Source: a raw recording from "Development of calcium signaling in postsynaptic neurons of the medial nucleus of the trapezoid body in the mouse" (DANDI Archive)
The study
The authors image calcium in neurons of the medial nucleus of the trapezoid body (MNTB), an auditory brainstem relay in which each neuron is driven by a giant glutamatergic synapse, the calyx of Held. Slices come from mice aged one day to three weeks, spanning hearing onset (about day 12), and receive transmitter receptor agonists or trains of electrical stimuli.

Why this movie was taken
It is one of many recordings made to compare calcium signalling across ages and stimuli. This slice is from a male mouse at postnatal day 14, stimulated electrically at 100 Hz; the same session holds 10 and 50 Hz recordings. Left: widefield GCaMP fluorescence (brighter when calcium rises), not bleach-corrected, fixed contrast. Right: dF/F against each pixel's running 40 s median after removal of a linear trend (black -2.6%, dark grey no change, white +7.9%); slow or sustained changes are suppressed. Paired light and dark edges there suggest movement; horizontal bands or uniform shifts may be optical. Every second raw frame from 31 to 223 of 240 is shown, about 2 s apart, 0 to 191.9 s, binned 4x4; motion is uncorrected. Stimulus times and scale are not recorded, and the view may be rotated or mirrored.

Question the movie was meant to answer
Does calcium in MNTB neurons change with 100 Hz stimulation at this age, and if so in which cells, when and for how long?

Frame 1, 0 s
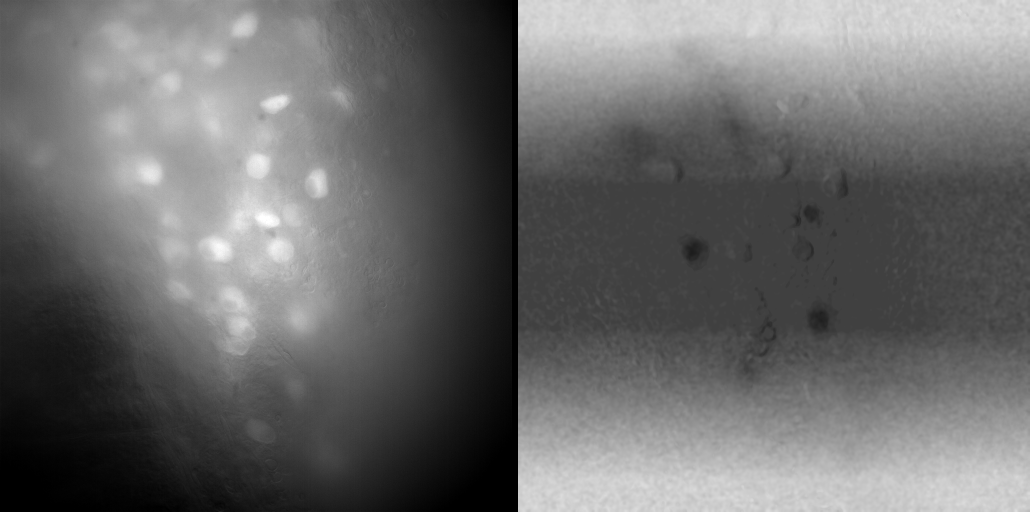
The MNTB is a sign-inverting relay: bushy-cell axons from the opposite cochlear nucleus each end in a calyx of Held on one principal neuron, which sends glycinergic inhibition to neighbouring olivary nuclei. Normally, calyceal glutamate opens AMPA receptors and fires the neuron nearly one-for-one. Calcium can then enter through glutamate receptors, NMDA receptors included, and through the L-, P/Q-, N- and R-type channels that maturing mouse MNTB neurons carry [PMC3289649], or leave stores via metabotropic glutamate receptors, before buffers and pumps clear it. At P14, just after hearing onset, Kv1 and Kv3 channels keep firing brief, so each spike may admit little calcium. A 100 Hz train asks whether that entry outpaces clearance.

The GCaMP-expressing neurons here are compact, rounded somata, probably principal cells, scattered through a wedge of neuropil; the blurred ones lie deeper. Their unequal brightness mixes expression, depth and resting calcium, so the brightest are not necessarily the most active. No soma stands out as a clear positive transient. Three dimmer or blurred cells sit below their own running median as whole, soma-shaped spots, perhaps because their calcium is lower now than at nearby times. Crescents on other somata suggest slight tissue movement, and the broad bands spanning cells and empty tissue alike are probably optical, not network activity.

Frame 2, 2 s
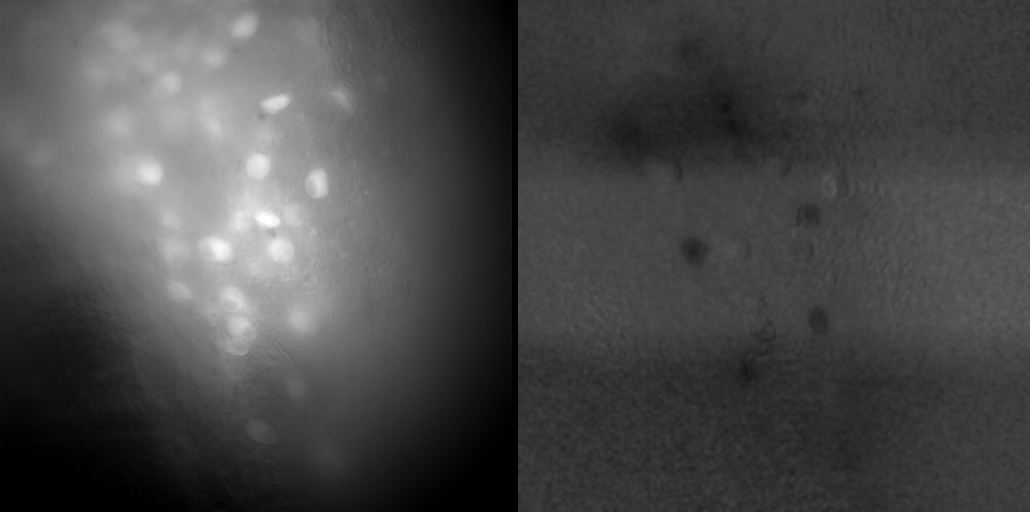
No neuron begins a calcium transient over these 2 s, so there is still no sign that a train has driven the postsynaptic cells. The same three somata remain below their own medians with little change, while the broad bands fade and partly reverse across cells and empty tissue. That mismatch strengthens the view that the bands are optical and makes a local, cell-based origin for the three dark spots more likely. Their steadiness looks more like a sustained low-calcium level than the rapid tail of a transient, with resting influx and extrusion probably near balance. Since the median spans tens of seconds, these cells may simply be brighter at other times in that window; inhibition need not be involved.

A diffuse deficit, faint before, is now clearer over the blurred cells in the upper part of the nucleus. It could be a shared lower calcium level in deeper somata and neuropil, but a focus shift could also produce it.

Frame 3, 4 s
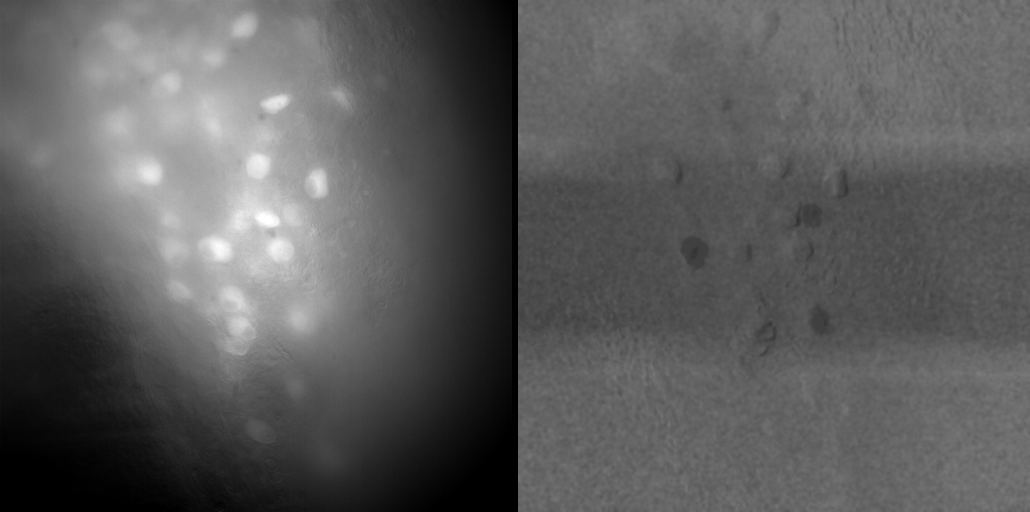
The neurons still show no calcium rise, so nothing here suggests that calyces are driving them hard enough to load the somata. That would fit a slice at rest: cutting the bushy-cell axons removes cochlear drive, and MNTB principal cells generally fire little without calyceal input.

The same three dim somata stay below their medians as the surrounding bands reverse again, which further supports a local origin. A brief spike-evoked transient would barely move a 40 s median, so these cells were probably brighter for much of the surrounding window. Prolonged calcium entry or store release could do that, but so could slow focus drift.

The diffuse deficit in the upper nucleus eases but does not clear: against cell-poor tissue at the same level it goes from about 0.8% to 0.5%, and the brighter band makes it look fainter than it is. A shared lower calcium level in these deeper cells and neuropil therefore remains possible, although a difference in focus would explain it as well. Crescents on neighbouring somata mark a small offset of the tissue from its usual position rather than calcium entry.

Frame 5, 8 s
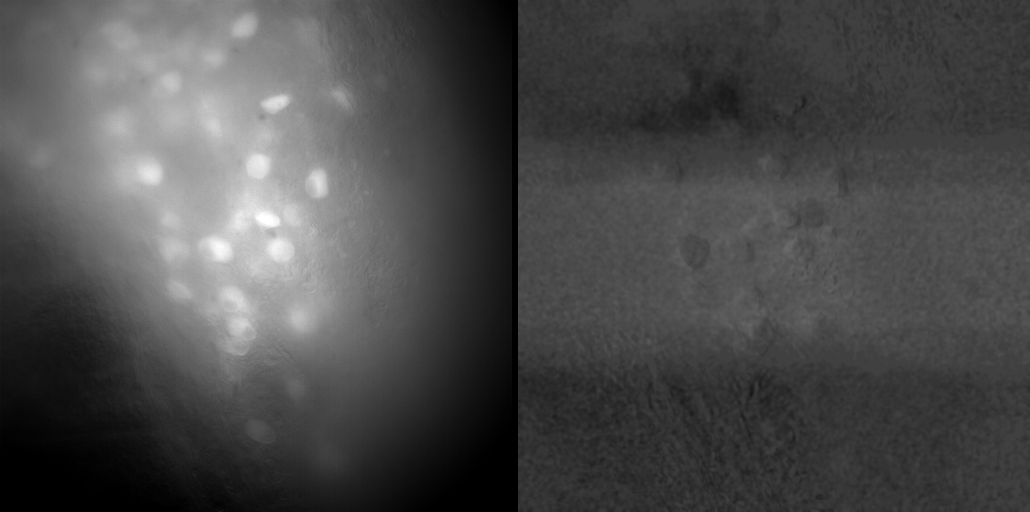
The three dim neurons are returning toward their own medians, as they would if calcium entry or release were slightly outpacing extrusion. All three lose contrast against nearby tissue, and the lowest, a blurred soma, has merged with it by 8 s while the other two remain faintly dark. Recovery over several seconds, within a few percent of median, is not the abrupt rise above baseline expected if calyces drove these cells at 100 Hz. The shared timing could mean a common input, but slow refocusing explains it at least as well, so my reading of a steady low-calcium level now looks less secure.

The deficit over the blurred upper cells, ragged-edged and spanning several somata and the neuropil between them, looks darker mainly because the band across it darkens. Against cell-poor tissue at the same level it changes by only a tenth or two of a percent, which argues against a fresh calcium fall there. Oblique, fibre-like texture sharpening below the nucleus also suggests a small tissue or focus shift. No evoked response is evident yet.

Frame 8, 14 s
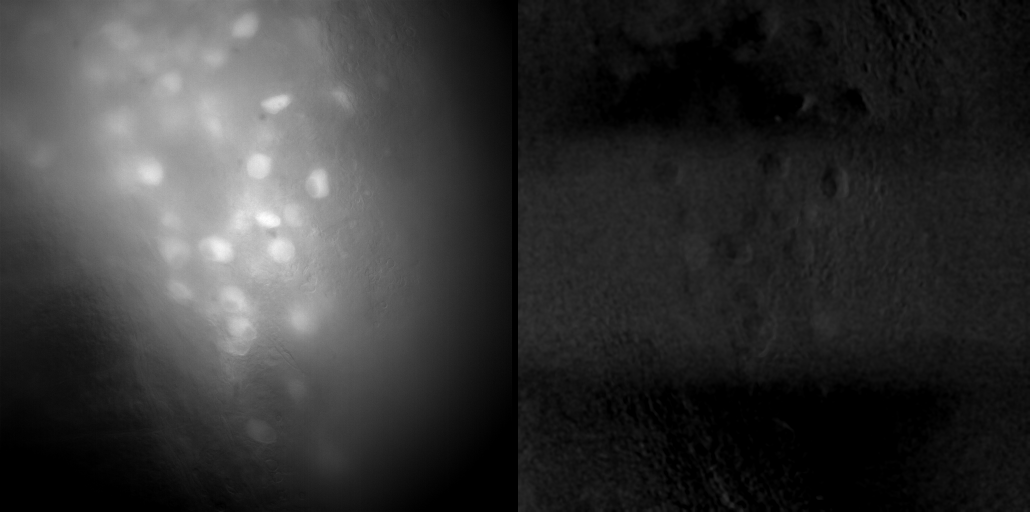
The three dim neurons have lost their deficit, with no evoked calcium rise. The left one blends into nearby tissue by 10 s and the right one by 12 s; at 14 s all three look, if anything, slightly lighter than their surroundings. Their drift over several seconds could reflect calcium influx or release slightly exceeding extrusion. However, they lie out of focus and crossed together, so a slow focus change is at least as likely.

The sharper somata show paired light and dark edges at 14 s, and the field has slipped slightly sideways, so the tissue moved rather than these cells loading calcium. The dark spot at the small upper-right cell, present since 10 s with a bright margin, probably has the same cause.

The upper nucleus swings from its median at 12 s to well below it at 14 s, as does nearly cell-free tissue below. That synchrony further undercuts a calcium fall there. Nothing yet indicates calyceal drive.

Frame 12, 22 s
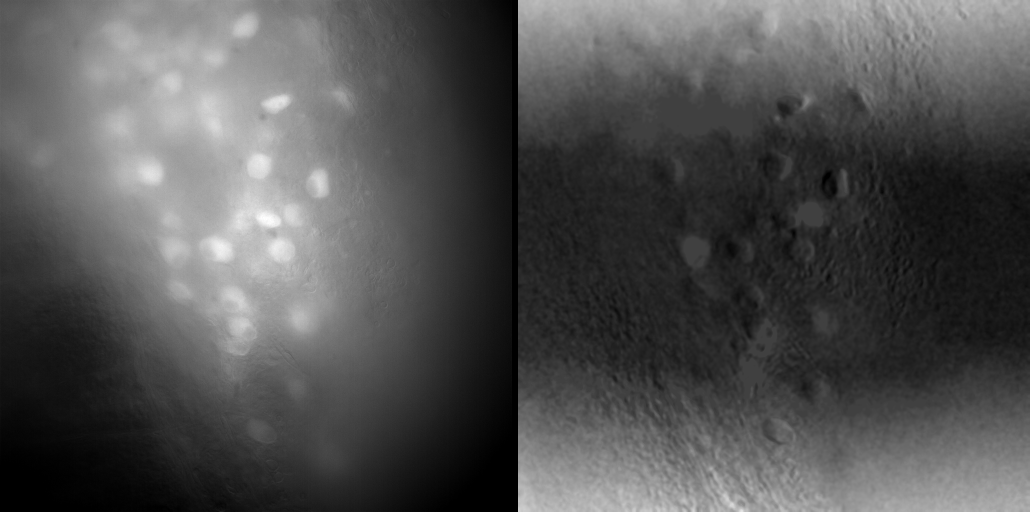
The three formerly dim neurons keep brightening against the neuropil, and the right one has begun to do so faster. Since 0 s the right soma has gained about 3% over its surroundings, more than half of that after 18 s; the left has gained about 2.5% steadily and the lower less. By 22 s the left and right somata sit at their own medians with the tissue slightly below, but a running median follows a climb this slow, so that match does not mean they are at baseline. Calcium may be accumulating, perhaps because influx or store release slightly exceeds extrusion.

The right soma's steepening is the nearest thing to an onset so far, and one surviving calyx could load one cell alone. A 100 Hz train should nevertheless raise calcium more sharply, and these cells are blurred, so slow refocusing could do the same. The sharper neurons instead show paired light and dark edges, strongest around 18 s, when the tissue is furthest displaced. The large brightening at 22 s above and below includes nearly cell-free tissue, so it is probably optical.

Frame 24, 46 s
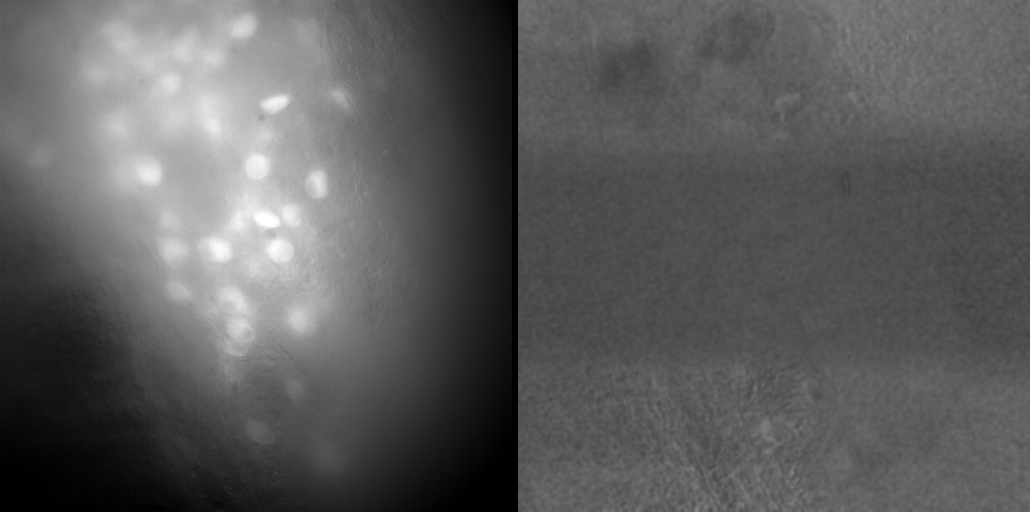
The three formerly dim MNTB neurons finish a slow climb and hold it. Against the neuropil the right soma is nearly 6% brighter by 28 s than at 0 s and still about 5% brighter at 46 s; the left and lower somata level off 3 to 4% up between 32 and 42 s. They merge with the neuropil in dF/F by 26 s only because their medians have caught up. A plateau reached over 10 to 30 s could be sustained calcium entry or store release, but in blurred cells it could equally be a lasting focus change. It lacks the sharp rise expected of a calyceal train.

The outer nucleus brightens at 42 s together with nearly cell-free tissue and stays brighter, so most of that step is optical. Within it, one blurred upper soma gains about 2% over its surroundings between 36 and 46 s and keeps it, unlike a brief transient. The dark patches over the upper cells by 46 s are therefore not a calcium fall; these cells sit under medians weighted by brighter moments within the same window. Local accumulation in the one soma is possible, but refocusing is at least as likely, and nothing ties it to a stimulus.

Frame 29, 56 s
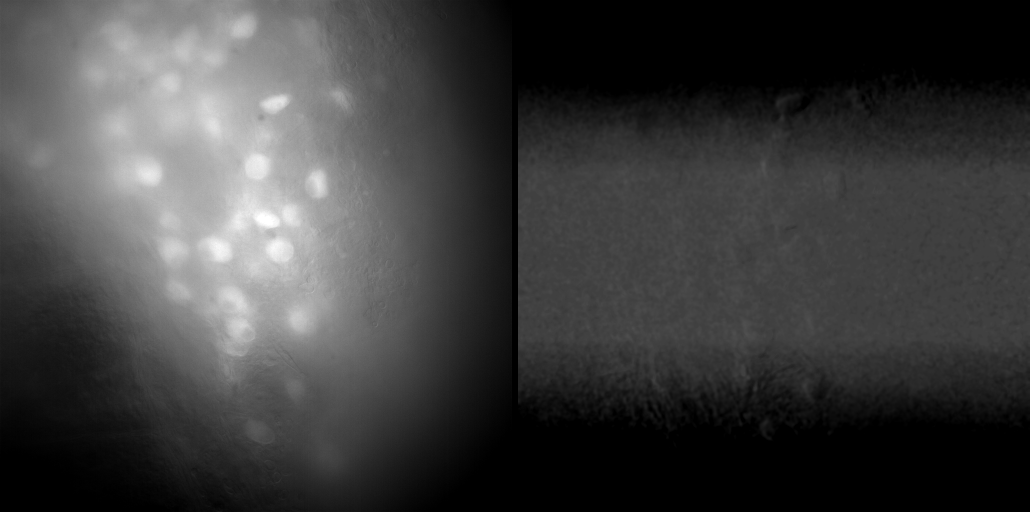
The readable MNTB neurons still load no detectable calcium. Through 56 s, the central somata stay at their medians apart from thin light and dark edges that appear around 52 s, which fit a slight tissue shift. If a train had been delivered by now, entry per spike was too small, or clearance too fast, to register here.

The blurred upper neurons remain below their medians from 46 to 54 s, but their fluorescence is not falling: against the neuropil they hold steady or creep up by about half a percent. The deficit thus marks cells that are brighter at other times in the window, not reduced calcium. The soma that brightened around 42 s keeps its gain, which fits a lasting focus change or sustained entry better than a brief driven transient.

At 56 s, the outer nucleus and cell-free tissue darken together within one 2 s step, with straight boundaries no cell could produce. This is almost certainly an illumination or readout dip; it hides the outermost neurons and cannot time a stimulus.

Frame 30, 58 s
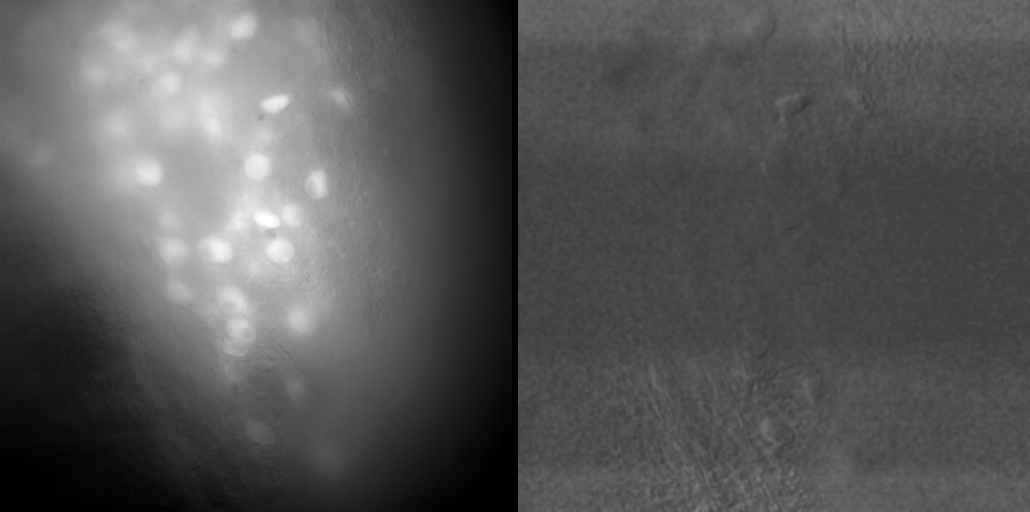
The MNTB neurons emerge from the dip with no calcium load. The outer nucleus and cell-free tissue return together to near or slightly above their medians within one 2 s step, far too uniformly for calcium extrusion or refilling in separate cells, which supports the optical reading at 56 s. The central somata, readable throughout, remain indistinguishable from the neuropil around them, so no lingering abrupt response follows the dip. A small transient that rose and decayed between the displayed frames, or a slow build-up that the running median follows, could still be missed.

A few blurred upper neurons still show faint dark patches although their fluorescence is not falling against the neuropil, so these remain an effect of the running median. The faint soma at the nucleus's lower tip and a blurred neighbour carry light crescents, with a dark opposite rim on the former, amid sharpened fibre-like texture, which fits a slight tissue shift rather than calcium entry.

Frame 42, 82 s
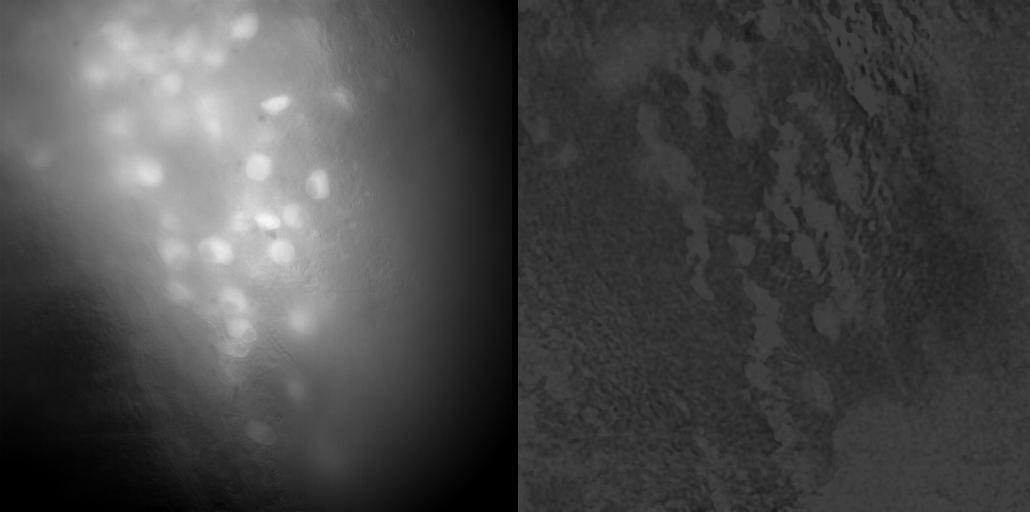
The MNTB neurons still show no abrupt calcium rise. The slice shifts slightly between about 60 and 68 s, with cells at the lower tip moving about twice as far as the uppermost ones, then lies almost still to 82 s. From 74 s, neuropil and tissue almost free of cells sink progressively below their medians while patches around the somata stay level. The raw fluorescence of the central nucleus has fallen nearly 4% since 56 s, so this is a slow dimming, probably from bleaching or defocus, and the level patches are pixels pinned to their medians, not calcium held in neurons.

Within that fall the cells separate by place. Some blurred upper somata gain 1 to 2% over their surroundings, the blurred soma near the lower tip gains about half a percent, and the central somata lose 1 to 2%. Opposite trends at different places and depths suggest slow tilting or refocusing of the slice rather than a shared calcium signal. Because a steady change lets the median follow it, flat somata exclude only abrupt, reasonably large transients.

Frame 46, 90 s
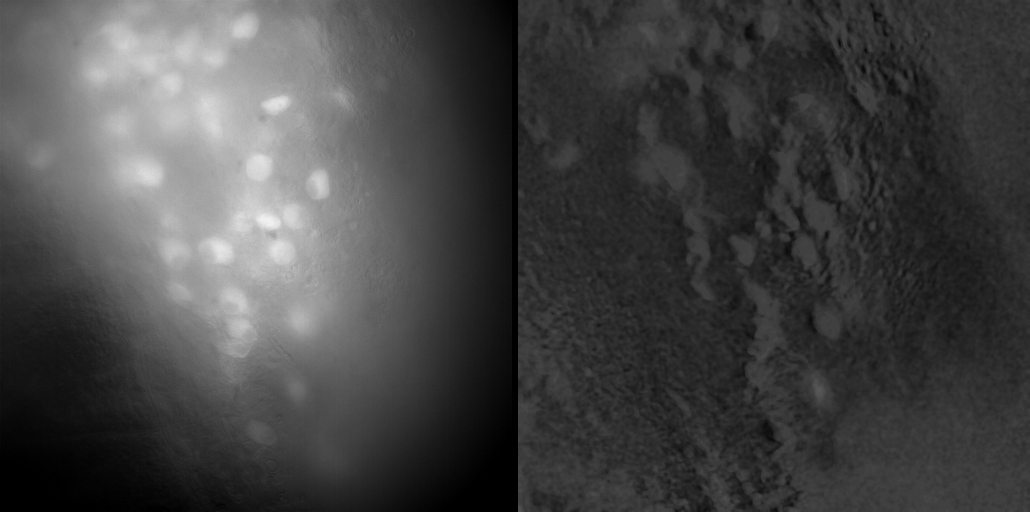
Most MNTB neurons still show no abrupt calcium load, but one blurred soma near the lower tip, probably the neighbour that carried a crescent at 58 s, now becomes the most cell-like candidate. It is near its median at 82 s, separates from the neuropil by 86 s and has a light centre slightly above median by 90 s; its brightness above the neuropil has grown by roughly a tenth. Because each calyx drives a single principal neuron, one surviving input could load one cell alone, and store release could give a climb this gradual. Yet a 100 Hz train should start entry more sharply, and this soma is out of focus.

Slow refocusing is the stronger explanation. Sideways movement over these 8 s is very small, but several blurred upper cells also gain on their surroundings while central somata lose, as a gradual tilt or focus change would make them. The neuropil sinks further, and dark flanks deepen beside somata that stay near their medians. Whether the lower soma decays independently of the drift will be the better test.

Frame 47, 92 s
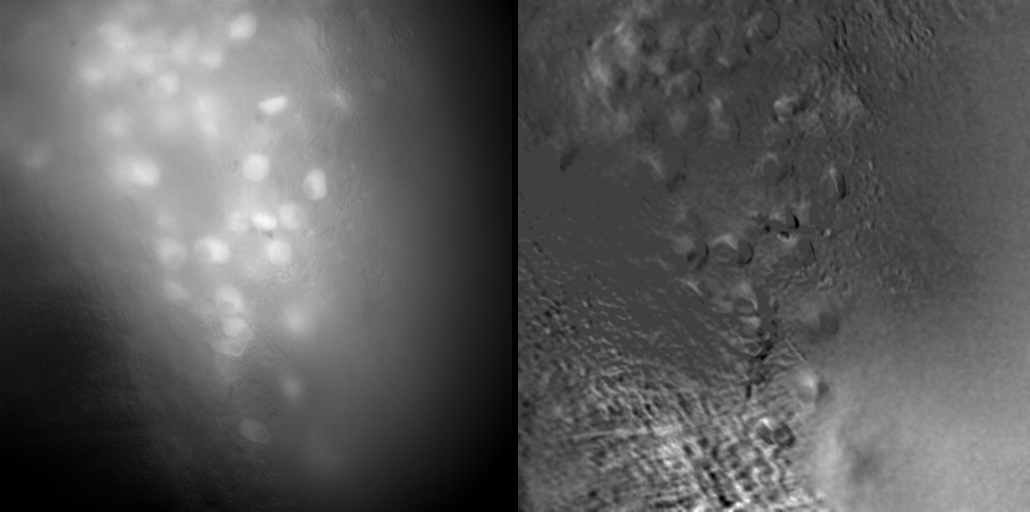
Two MNTB neurons at the lower end of the nucleus brighten abruptly in this 2 s step, just as the slice itself lurches. Followed through the movement, the tip soma and its blurred neighbour each become about a quarter brighter above the local neuropil, as whole cells. For the tip soma this is a sudden start from a flat baseline. An abrupt calcium load in two cells, with most others unmoved, is what a train would give if few calyces remained connected. In other recordings of this series that cover the same frame numbers, cells also brighten abruptly at about this time, so the train was probably delivered here.

The somata slip toward their newly lighter flanks, those near the lower tip by about twice as much as the uppermost ones, so the tissue is probably deforming or pivoting. That slip produces most rim pairs, and a focus change with it could exaggerate the two rises. Neuropil and nearly cell-free tissue brighten too, by one to a few percent, most strongly beside the lower nucleus. Activated fibres could contribute, but this signal is not cell-specific and may be partly optical.

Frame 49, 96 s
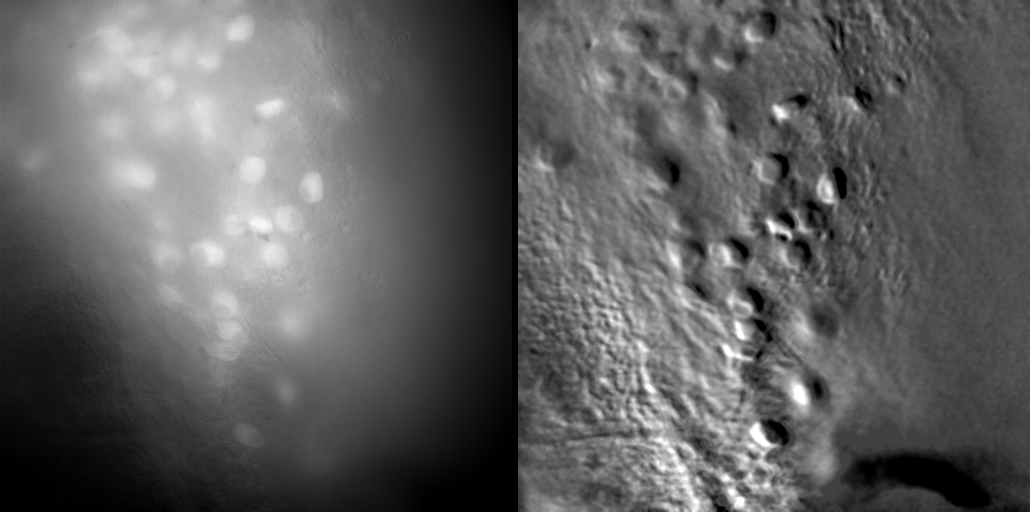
The two lower MNTB neurons hold or extend their rise while the slice reaches its furthest slip and starts back. The blurred neighbour peaks at 94 s, over a third brighter above the neuropil than at 90 s, and barely changes by 96 s. The tip soma keeps climbing and is about 40% up at 96 s, although the tissue has stopped moving outward. Its cytoplasm brightens more than its round, eccentric nucleus, within an outline that stays sharp. That favours GCaMP reporting cytosolic calcium over simple displacement, though refocusing could still contribute. Several other blurred somata step up by about 1%, while the sharp central somata show no whole-cell rise and some lose about 1% against the neuropil.

The slip spans both steps, 90 to 92 and 92 to 94 s, and amounts to about half a cell length at the lower tip and half that distance at the top, which supports pivoting or stretching. Light and dark flanks on most somata come from it. The broad brightening of neuropil and nearly cell-free tissue peaks at 94 s and begins to fade. A sharp-edged dark crescent beyond the lower tip is probably the shadow of something out of focus, perhaps an anchor or electrode, rather than a calcium fall.

